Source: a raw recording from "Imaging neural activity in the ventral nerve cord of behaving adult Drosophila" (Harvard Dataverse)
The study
The authors open the dorsal thorax of tethered adult female flies and use two-photon imaging to record nerve cord populations and selected ascending and descending neurons while the fly behaves on an air-supported ball.

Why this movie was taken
It is one whole trial (fly 1, 2 May 2017) of a set made to assess Moonwalker Descending Neurons (MDNs), whose artificial activation was already known to cause backward walking but whose natural activity was unknown. Left: x-z cross-section of the neck connective; GCaMP6s cyan (calcium), tdTomato red (activity-independent), both white. Spots are not individually identified and may include other axons; the fly's left/right is unrecorded. 0.123 µm/px horizontally; depth scale unknown, and optics elongate spots. Each frame averages 2 scans, smoothed, without added motion correction; changes shared by both colours suggest tissue motion. Right: infrared side view, one snapshot per frame, with computed yellow tint on pixels that moved; black where video is missing (covers 0.8-245.4 s). Steps and walking direction are not resolved. 300 frames, 0.821 s apart, 0-245.4 s. No air puff detected; no control group. Whether the paper's analysis used this trial is not stated.

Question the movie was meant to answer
Does calcium in the labelled axons change during spontaneous behaviour, and how do any changes relate to the fly's movements?

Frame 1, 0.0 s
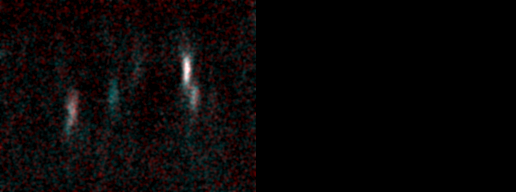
The neck connective carries the commands the fly's brain sends to the leg circuits of the nerve cord, and this cross-section cuts through a few of its labelled axons. In other work, Moonwalker Descending Neurons have their cell bodies in the brain, two per hemisphere, and send axons to the nerve cord; forcing them to fire makes flies walk backward. When such an axon spikes, calcium enters through voltage-gated channels and binds GCaMP6s, which brightens and then fades over a second or more, so spikes blur together. tdTomato ignores calcium, so a rise in GCaMP6s alone suggests activity, while a joint change suggests the tissue moved. The trial asks whether these axons become active on their own, and during which movements.

At the start, one axon carries strong signal from both proteins, with a dimmer neighbour almost touching it. Across the connective, another axon shows relatively more tdTomato, while a profile between them shows mostly GCaMP6s. That imbalance could reflect calcium, uneven expression or a different cell type, and the pairing resembles MDN anatomy without proving identity. A single frame gives no baseline, so none can be called active, and behaviour video has not yet begun.

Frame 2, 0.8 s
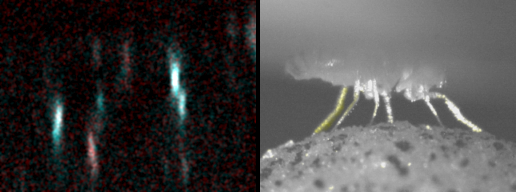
Calcium probably rises in axons on both sides of the connective while the fly moves a leg. The lateral axon that earlier showed relatively more tdTomato now shines mostly with GCaMP6s, its balance almost doubling, and the close pair opposite also shifts toward GCaMP6s, most clearly in its formerly dim member. If these are the same axons, fixed expression cannot explain the reversal; spikes admitting calcium would. The profile between them does not brighten, so the change is selective.

The nerve tissue has also moved: the main axons shift together by just under 2 µm, and a new tdTomato-rich profile enters the section deep in the connective. Movement may therefore contribute to the brightening, though it does not readily explain the change in balance.

The fly stands on the ball and moves one leg strongly, probably a hind leg. The leg could be answering the axons, or the axons could carry a signal about movement; one interval cannot show which came first.

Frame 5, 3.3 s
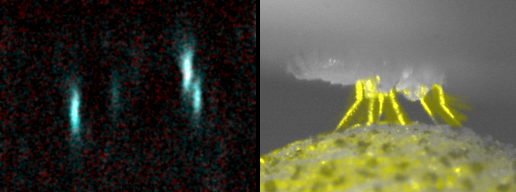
The fly goes from standing to vigorous movement, probably walking, while the axons keep taking up calcium. At 1.6 s its legs are still, yet the lateral axon already carries more GCaMP6s relative to tdTomato than at 0.8 s, and it and the pair's weaker member are richer still by 2.5 s. The cord holds its place through these moments, so tissue motion cannot explain the climb. By 2.5 s most legs are moving, and by 3.3 s the ball turns too, though its direction cannot be read. Calcium was therefore rising before this bout. That fits a signal preceding movement, but continued firing, or slow GCaMP6s build-up, after the earlier leg movement would look the same.

The bout then moves the nerve cord. The main axons shift sideways together by about 2 µm, and the tdTomato-rich profiles drop out of the section, probably because leg and thoracic muscles pull the tissue. The lateral axon and the pair's weaker member reach their richest balance at 3.3 s, only slightly above 2.5 s, so a fresh response to the bout is not established.

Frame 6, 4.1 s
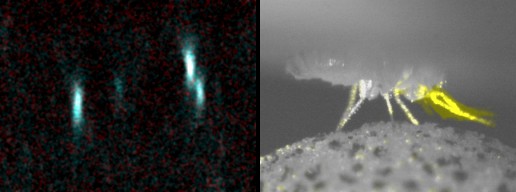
The fly stops its walking-like bout and switches within one interval to something that looks like grooming. The ball is almost still and the other legs stay planted, while the legs at one end lift off together and reach outward with their tips close, as when flies rub a pair of legs. These are probably forelegs, since the long, tapering body part beyond the opposite legs looks like the abdomen, but a single snapshot cannot confirm rubbing.

Calcium does not follow this switch clearly. GCaMP6s stays bright in the lateral axon and the opposite pair, and the profile between them remains dim. The axons look slightly richer in tdTomato, hinting at a small fall in calcium, but the difference is near frame-to-frame variation. They shift together by under 1 µm, so the cord stays steadier than when the bout began. Lingering GCaMP6s signal could mask a drop in spiking, or these axons may keep firing regardless of the movement.

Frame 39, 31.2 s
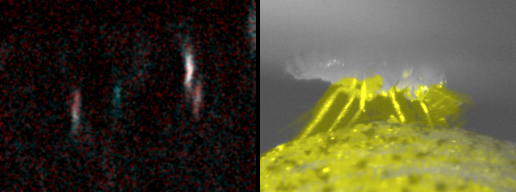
Calcium drains slowly from the main axons while the fly stands nearly motionless for about 25 s. GCaMP6s is already weaker at 8.2 s and keeps falling relative to tdTomato through 26.3 s, most clearly in the lateral axon and the pair's weaker member; the stronger member follows later. The axons barely shift, so motion explains little. The decline outlasts GCaMP6s's usual decay, suggesting that spiking tapered off or calcium cleared slowly. Bleaching is less likely, because the lateral axon returns towards its tdTomato-rich balance at 0.0 s. This weakens my earlier suggestion of firing regardless of movement.

The profile between them stays GCaMP6s-rich, probably reflecting different expression or another cell type.

The fly starts moving by 30.4 s, and at 31.2 s most legs and the ball move vigorously, probably in walking. Calcium does not rise with this bout: the lateral axon and the pair's weaker member are tdTomato-rich and still falling, while the stronger member remains nearly balanced. Leg movement therefore need not come with rising calcium here. The axons may serve only certain movements, or the bout may be too new for calcium to have risen.

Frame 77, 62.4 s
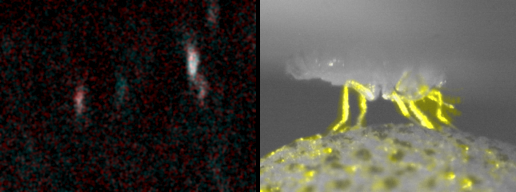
Calcium in the main axons falls to its floor during a vigorous bout, then returns in two separate waves. The pair's stronger member, still bright at 31.2 s, loses most of its GCaMP6s by 34.5 s while legs and ball move hard. By 41.9 s the fly stands still and all three axons are strongly tdTomato-dominated. My suggestion at 31.2 s that the bout was too new for calcium to have risen now looks less likely.

Movement resumes at 46.0 s with calcium still at the floor, and GCaMP6s rises only afterwards: both sides gain between 46.8 and 50.9 s, fall again by 54.2 s although the fly keeps moving, and rise a second time to about 60 s. Renewed spiking probably explains both waves, which bleaching cannot. Tissue motion doubles the profiles at 36.1 and 57.5 s, yet their protein balance differs. By 62.4 s the lateral axon has lost much of its gain while the stronger member keeps most.

The first wave follows the start of movement. At 55.8 s, and again at 61.6 and 62.4 s, the ball's markings drift slowly toward the head, as when a fly backs up, and calcium is raised around these moments. That suits reversal-related firing, but most of the movement is too fast for its direction to be followed.

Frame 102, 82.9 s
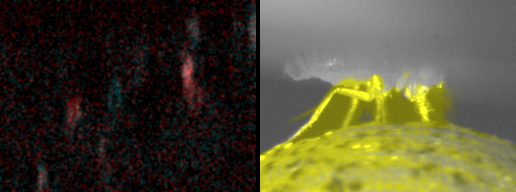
Calcium falls again in the pair's stronger member while the fly stands, and renewed movement brings back only a small, short rise. By 65.7 s the fly stands still and this axon has already lost GCaMP6s relative to tdTomato; the decline continues through 68.9 s. The tissue is steady while the fly stands, so a drop in spiking probably explains the loss. The pair's weaker member and the lateral axon stay tdTomato-rich.

Movement resumes by 71.4 s, probably as walking, with calcium still falling. From about 74 s the stronger member and the lateral axon gain GCaMP6s together, peak modestly near 77 s and sink again by 79.6 s, which suggests a weak burst of firing on both sides. At 82.9 s the ball is blurred by fast motion, yet both main sites are strongly tdTomato-dominated. The axons therefore do not simply report how vigorously the fly moves, which weakens a simple arousal explanation and leaves selective tuning, perhaps to walking direction, possible.

The cord also shifts by about 1 µm at 82.9 s, and deep profiles carrying both proteins enter the section. They probably reflect tissue displacement rather than newly active axons.

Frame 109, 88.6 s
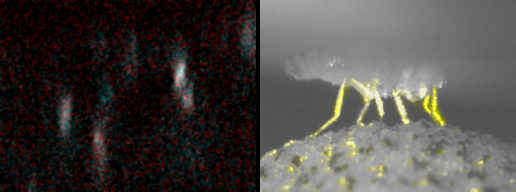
Calcium rises again in axons on both sides of the connective just as the fly brings a fast bout, probably of walking, to a halt. The lateral axon and the close pair stay strongly tdTomato-dominated while the ball spins through 85.4 s. The ball has slowed by 87.0 s, GCaMP6s is clearly gaining by 87.8 s, and at 88.6 s the lateral axon and the pair's stronger member are bright in both proteins while the fly almost stands still.

Renewed spiking on both sides probably explains the rise, because the profile between them stays dim. The cord also shifts by just over 1 µm and a deep profile enters the section, so motion may add to the brightness, but it does not easily explain the changed balance.

The axons thus stayed low through vigorous movement and rose as it slowed. In larvae, MDNs halt forward crawling as well as driving backward crawling [PMC6097840], so a stopping signal is possible here. Between 87.0 and 88.6 s the near face of the ball also swings toward the head, which fits a turn by the fly better than straight backing. The axons could thus serve the slowing or the turn, or respond to either.

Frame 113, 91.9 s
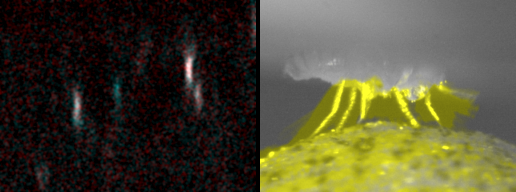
Calcium climbs further on both sides of the connective as the fly starts moving again, then begins to fall while it keeps moving. By 89.5 s the legs and ball are in motion, probably walking, and the lateral axon and close pair are distinctly GCaMP6s-rich. They stay so at 90.3 s, look more balanced at 91.1 s, and by 91.9 s the pair has shifted back toward tdTomato although movement is still vigorous.

The standstill at 88.6 s was thus a brief pause, so a pure stopping signal now looks less likely. Between 88.6 and 89.5 s the near face of the ball continues to swing toward the head, as it did before the pause, so the fly probably goes on turning the same way while calcium climbs. A signal linked to turning or reorienting fits this stretch better than one for stopping; after 89.5 s the ball moves too fast for its direction to be followed.

The axons appear doubled at 89.5 and 90.3 s, probably because the cord moved between averaged scans, making the peak's size uncertain. The cord ends just over 1 µm to one side, with the deep tdTomato-rich profile almost gone.

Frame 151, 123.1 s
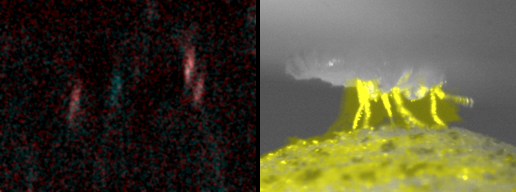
Axons on both sides of the connective fire a stronger burst, probably together, as the fly turns slowly and almost stops. GCaMP6s stops falling at 92.8 s and climbs from 93.6 s while the ball slows; between 93.6 and 94.4 s its near face swings toward the head, as in a turn, and by 95.2 s it hardly moves. By 96.8 s the lateral axon and both members of the pair are strikingly GCaMP6s-rich, while the profile between them stays dim. Tissue motion doubles the axons, but both copies share the altered balance, so calcium entry from spiking is the likelier cause.

Calcium remains raised at 102.6 s as stepping resumes. The lateral axon and the pair's weaker member have faded by 105.9 s, the stronger member later, and all are low soon after the fly stops at 110.8 s. This slow fall suggests continued spiking, so a brief transition signal alone fits less well.

A small second rise follows while the fly stands: from 113 to 116.6 s GCaMP6s creeps up on both sides with the cord steady, so the axons probably begin firing before the next bout. As that bout becomes vigorous it drains away again by 119.9 s, and through 123.1 s fast movement does not restore calcium. The axons may therefore favour slow stepping or turning over fast movement.

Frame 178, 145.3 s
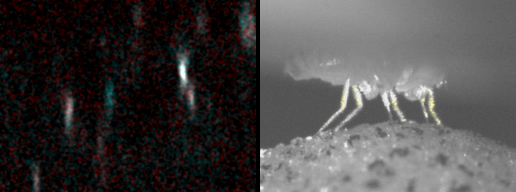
The main axons stay quiet through more than ten seconds of vigorous movement, then take up calcium as the bout ends. The lateral axon and the close pair remain tdTomato-dominated through 134.6 s while the legs stride and the ball turns, probably in walking. GCaMP6s edges up from about 138 s and rises steeply on both sides between 141.2 and 143.7 s, with the legs still moving and the ball slowing. It peaks in all three axons at about 143.7 to 144.5 s, just before the fly stands at 145.3 s, and the pair's weaker member gains in proportion to the others.

Renewed spiking probably explains this. The cord shifts by about 1 µm around the peak, but the change in balance began before that shift, and the profile between them shows no comparable rise.

This repeats the pattern at 88.6 s, so a stopping-related signal regains some support. Because the rise starts before standstill, it is not just a response to a completed stop. Standing alone is not enough, since calcium was low at 41.9 and 112.4 s. When the rise is only beginning, at 140.4 and 141.2 s, the ball still rolls toward the tail, as in forward walking; a brief turn or reversal could still fall between 141.2 s and the stop.

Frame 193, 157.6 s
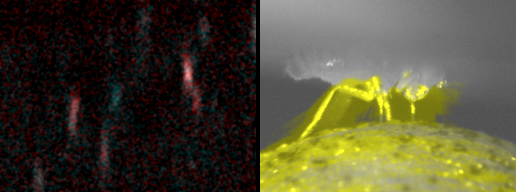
Calcium drains from the main axons as the fly leaves its pause and starts a long, vigorous bout, probably of walking. By 147.7 s the legs and ball are moving and the lateral axon is already tdTomato-dominated, while the pair's stronger member still holds some GCaMP6s. That axon fades through 149.4 and 151.0 s, and both sides stay low through 157.6 s while the ball turns fast. A loss over seconds fits spiking that stopped near movement onset, with GCaMP6s decaying afterwards; the balance stays low as the cord shifts by about 1 µm, so motion does not explain it. The deep tdTomato-rich profile comes and goes, probably with that motion.

Unlike at 89.5 s, restarting brings no visible calcium rise, which weakens the idea that these axons mark every stop-and-restart transition. At 149.4, 150.2 and 152.7 s the ball's markings roll toward the tail, so the fly is probably walking forward there, and low calcium in forward walking would suit MDNs. The axons are probably silent, or perhaps inhibited. One slow headward drift of the ball, at 151.9 s, passes without any rise, so not every small backward step comes with visible calcium.

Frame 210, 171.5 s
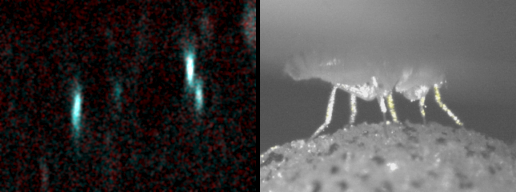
The axons on both sides of the connective switch on twice in this interval, with a partial fall between. Both stay tdTomato-dominated at 160.0 s. The ball almost stops at 161.7 s, and by 162.5 s GCaMP6s has jumped in both pair members and the lateral axon, staying high to about 165 s while the fly steps on. Calcium then declines through renewed fast motion at 166.6 s, to an intermediate level by 169.1 s.

The ball is still by 169.9 s with calcium only beginning to recover, and most of the second rise comes afterwards: by 171.5 s the lateral axon and both pair members are strongly GCaMP6s-rich and the fly stands almost still. A shared burst of spiking probably explains this: the profile between them stays dim, and the cord shifts by less than 1 µm, which cannot reverse the balance.

Both rises follow a stop or near-stop, which strengthens the link to halting. Here the halt comes first, unlike at 145.3 s, so at least this burst cannot be what starts the stop; the axons may instead hold the fly still, prepare its next movement, or respond to having stopped. Slow GCaMP6s rise could still hide spiking that began shortly before the halt.

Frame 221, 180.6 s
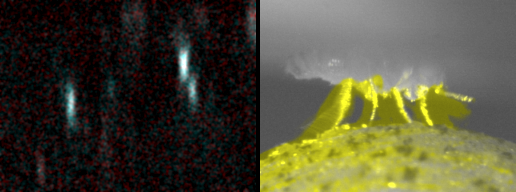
Calcium peaks and then slowly drains while the fly stands almost motionless, and the fall continues when it starts to move again. GCaMP6s still climbs after 171.5 s, to a peak at about 172 to 174 s, a few seconds into the standstill. The pair's stronger member and the lateral axon then shift toward a more even balance with tdTomato by 177.3 s, with the weaker member lagging. The cord is steady throughout this pause, so motion cannot explain the change. Spiking probably tapered off over seconds, although GCaMP6s decay after a large burst could prolong the signal.

By 178.9 s the legs and ball move vigorously, probably in walking, yet no new calcium rise appears. At 180.6 s the main axons have less GCaMP6s but are not yet tdTomato-dominated; the cord has shifted by just under 1 µm, so their dimming is partly uncertain.

Because the decline began before movement, walking onset is not needed to quiet these axons, which weakens my suggestion of inhibition at 157.6 s. Firing that outlasts the halt by a few seconds and then fades, rather than activity throughout standing, fits best.

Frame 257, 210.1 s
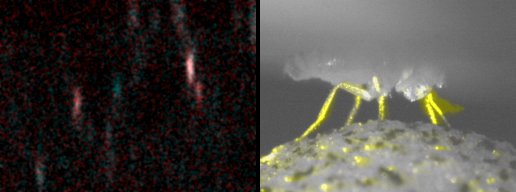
The main axons lose most of their calcium, regain some during slow stepping, and fall quiet once the fly stands. GCaMP6s drops to a tdTomato-rich balance in the lateral axon and the pair's weaker member by 183.9 s. The near face of the ball then swings toward the head up to 185.5 s, as in a turn, and by 186.4 s all three axons have gained again. The stronger member stays raised until the fly halts at 190.4 s; only then does it drain, and by 195.3 s all three are tdTomato-dominated. The cord is nearly steady across this pause, so spiking probably stopped around the halt while leftover calcium cleared.

This halt lacks the strong rise seen at 171.5 s: a modest rise came before it, and standing brought a fall. That weakens a general stopping signal; these axons probably fire around only some halts.

The fly moves briefly at 198.7 and 199.5 s, and all three axons gain modestly, peaking at about 200 to 201 s as it stands again. This too fades within seconds. A last weak gain near 207 s is gone by 210.1 s. By then the ball rolls toward the tail, as in forward walking, with calcium low.

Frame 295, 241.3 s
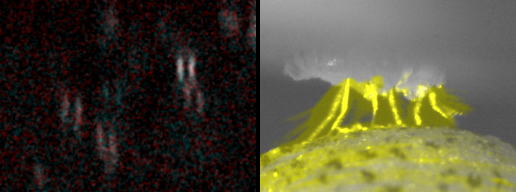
Axons on both sides of the connective take up calcium again as the fly goes from vigorous movement to standing, and most of that signal then persists through mixed behaviour. They are low at 211.8 s while the ball rolls toward the tail, as in forward walking. GCaMP6s begins to climb by 215.0 to 215.9 s, before the halt; the near face of the ball swings toward the head at 216.7 and 217.6 s, as in a turn, and the fly stands by 218.4 s. At 220.8 s the lateral axon and the close pair carry strong GCaMP6s, though less than at 171.5 s. With the cord almost back in place, renewed spiking is the likelier cause.

By 225.7 s the pair's weaker member has lost some GCaMP6s although the fly has not moved. It regains it by 227.4 to 229.1 s while the fly still stands, just before the next short bout, so these axons probably fire again ahead of that movement. At 236.4 s the pair remains GCaMP6s-rich in a standing fly.

Vigorous movement at 241.3 s accompanies a more even protein balance, hinting at falling calcium, but the cord's shift of about 1.5 µm doubles and dims the axons. Firing around some slowing or turning movements, and before others, still fits.

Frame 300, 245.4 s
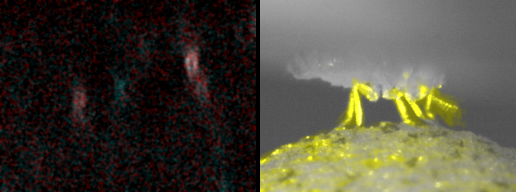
The main axons lose their calcium while the fly keeps moving, so the trial ends with them quiet. The lateral axon and the pair's weaker member are already tdTomato-rich by 242.1 s, while the stronger member holds GCaMP6s until about 243 s and then fades, the same order as in some earlier declines. This supports the fall suspected at 241.3 s. Spiking probably stopped near the start of the bout, leaving GCaMP6s to decay. The cord moves about 1 µm and the deep profile leaves the section, so overall dimming is partly motion, but the changed balance is not. The profile between them stays GCaMP6s-rich.

The ball slows briefly at 243.8 s while the legs keep moving, yet calcium does not rise, so slowing alone is not enough.

Across the trial, calcium in these axons probably did change spontaneously, on both sides together. Several rises came around slowing, turning or halting, and fast movement often accompanied low calcium, including stretches where the ball rolled as in forward walking. Reversal tuning remains a guess, because only slow movements can be given a direction and the axons are not identified.

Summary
Descending axons carry brain commands through the neck connective to leg circuits in the nerve cord. Spikes admit calcium, which brightens GCaMP6s but not tdTomato, so a changed balance between the two suggests activity better than brightness alone does. Here a lateral axon and a close pair opposite it probably changed activity together, repeatedly and without a detected air puff. GCaMP6s climbed from 0.8 to 3.3 s, then drained to a low near 41.9 s. Two partial waves followed, at about 47-51 and 56-60 s, and a weak one near 77 s. Clear rises came at 87.8-90.3, 94.4-102.6, 142.0-146, 162.5-165.8, 170.8-180 and from 215 s, the last persisting to about 238 s; smaller ones came near 116.6, 186-190 and 200-201 s. Between them calcium fell over seconds, often during vigorous movement, probably walking, and the main axons ended quiet at 245.4 s. A profile between them stayed GCaMP6s-rich without comparable rises. Leg and body movements shifted the cord by 1 to 2 µm, sometimes doubling the axons.

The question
The movie answers it partly. Calcium probably did change during spontaneous behaviour: the same axons are GCaMP6s-rich at 171.5 s, with the fly almost still, and tdTomato-rich at 245.4 s, with it moving. Several rises came around slowing or halting (88.6, 95.2, 145.3, 161.7, 169.9, 218.4 s), while vigorous movement often accompanied low calcium (82.9, 134.6, 157.6 s). The relation is loose: calcium was also low in standing flies (41.9, 195.3 s), rose after movement began (47-51 s), and crept up in a standing fly before a bout (116.6 s). Direction can be followed only in slow intervals. There, the ball often turned as in a turn by the fly around rises (87.8-89.5, 94.4, 185.5, 216.7 s), drifted as in slow backing at 55.8 and 62.4 s, and rolled as in forward walking when calcium was low (149.4-152.7, 211.8 s). This link is weak, has exceptions (151.9 s), and comes from one trial. Slow GCaMP6s decay blurs the order of events. With axon identity unresolved, backward-walking tuning and causation remain untested.

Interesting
Axons on opposite sides rise and fall together almost throughout (96.8, 171.5 s). They may share brain input or be coupled: in other work, the four MDNs are joined by gap junctions that let them fire synchronously [PMC13001486, a preprint]. I am confident they rise together, but not why; paired recordings, or removing the coupling, would test this.

The pair's stronger member often loses GCaMP6s last (31.2, 147.7, 243 s). Neighbouring axons may fire differently, or differ in GCaMP6s level or calcium clearance; its brightest signal also reaches the display limit, which could delay its apparent fall. Confidence is moderate; unclipped recordings of single labelled neurons, with decay measured after evoked spikes, would separate these.

Only some halts come with a strong rise, and its timing varies: before standstill at 143.7 s, after it at 171.5 s, and a fall instead after 190.4 s. The axons could encode how the fly stops, such as with a turn or brief reversal, or the brain could gate them by state. Confidence is low; tracking ball rotation and legs at high speed, with faster calcium or voltage imaging, then silencing the axons during halts, would test this.

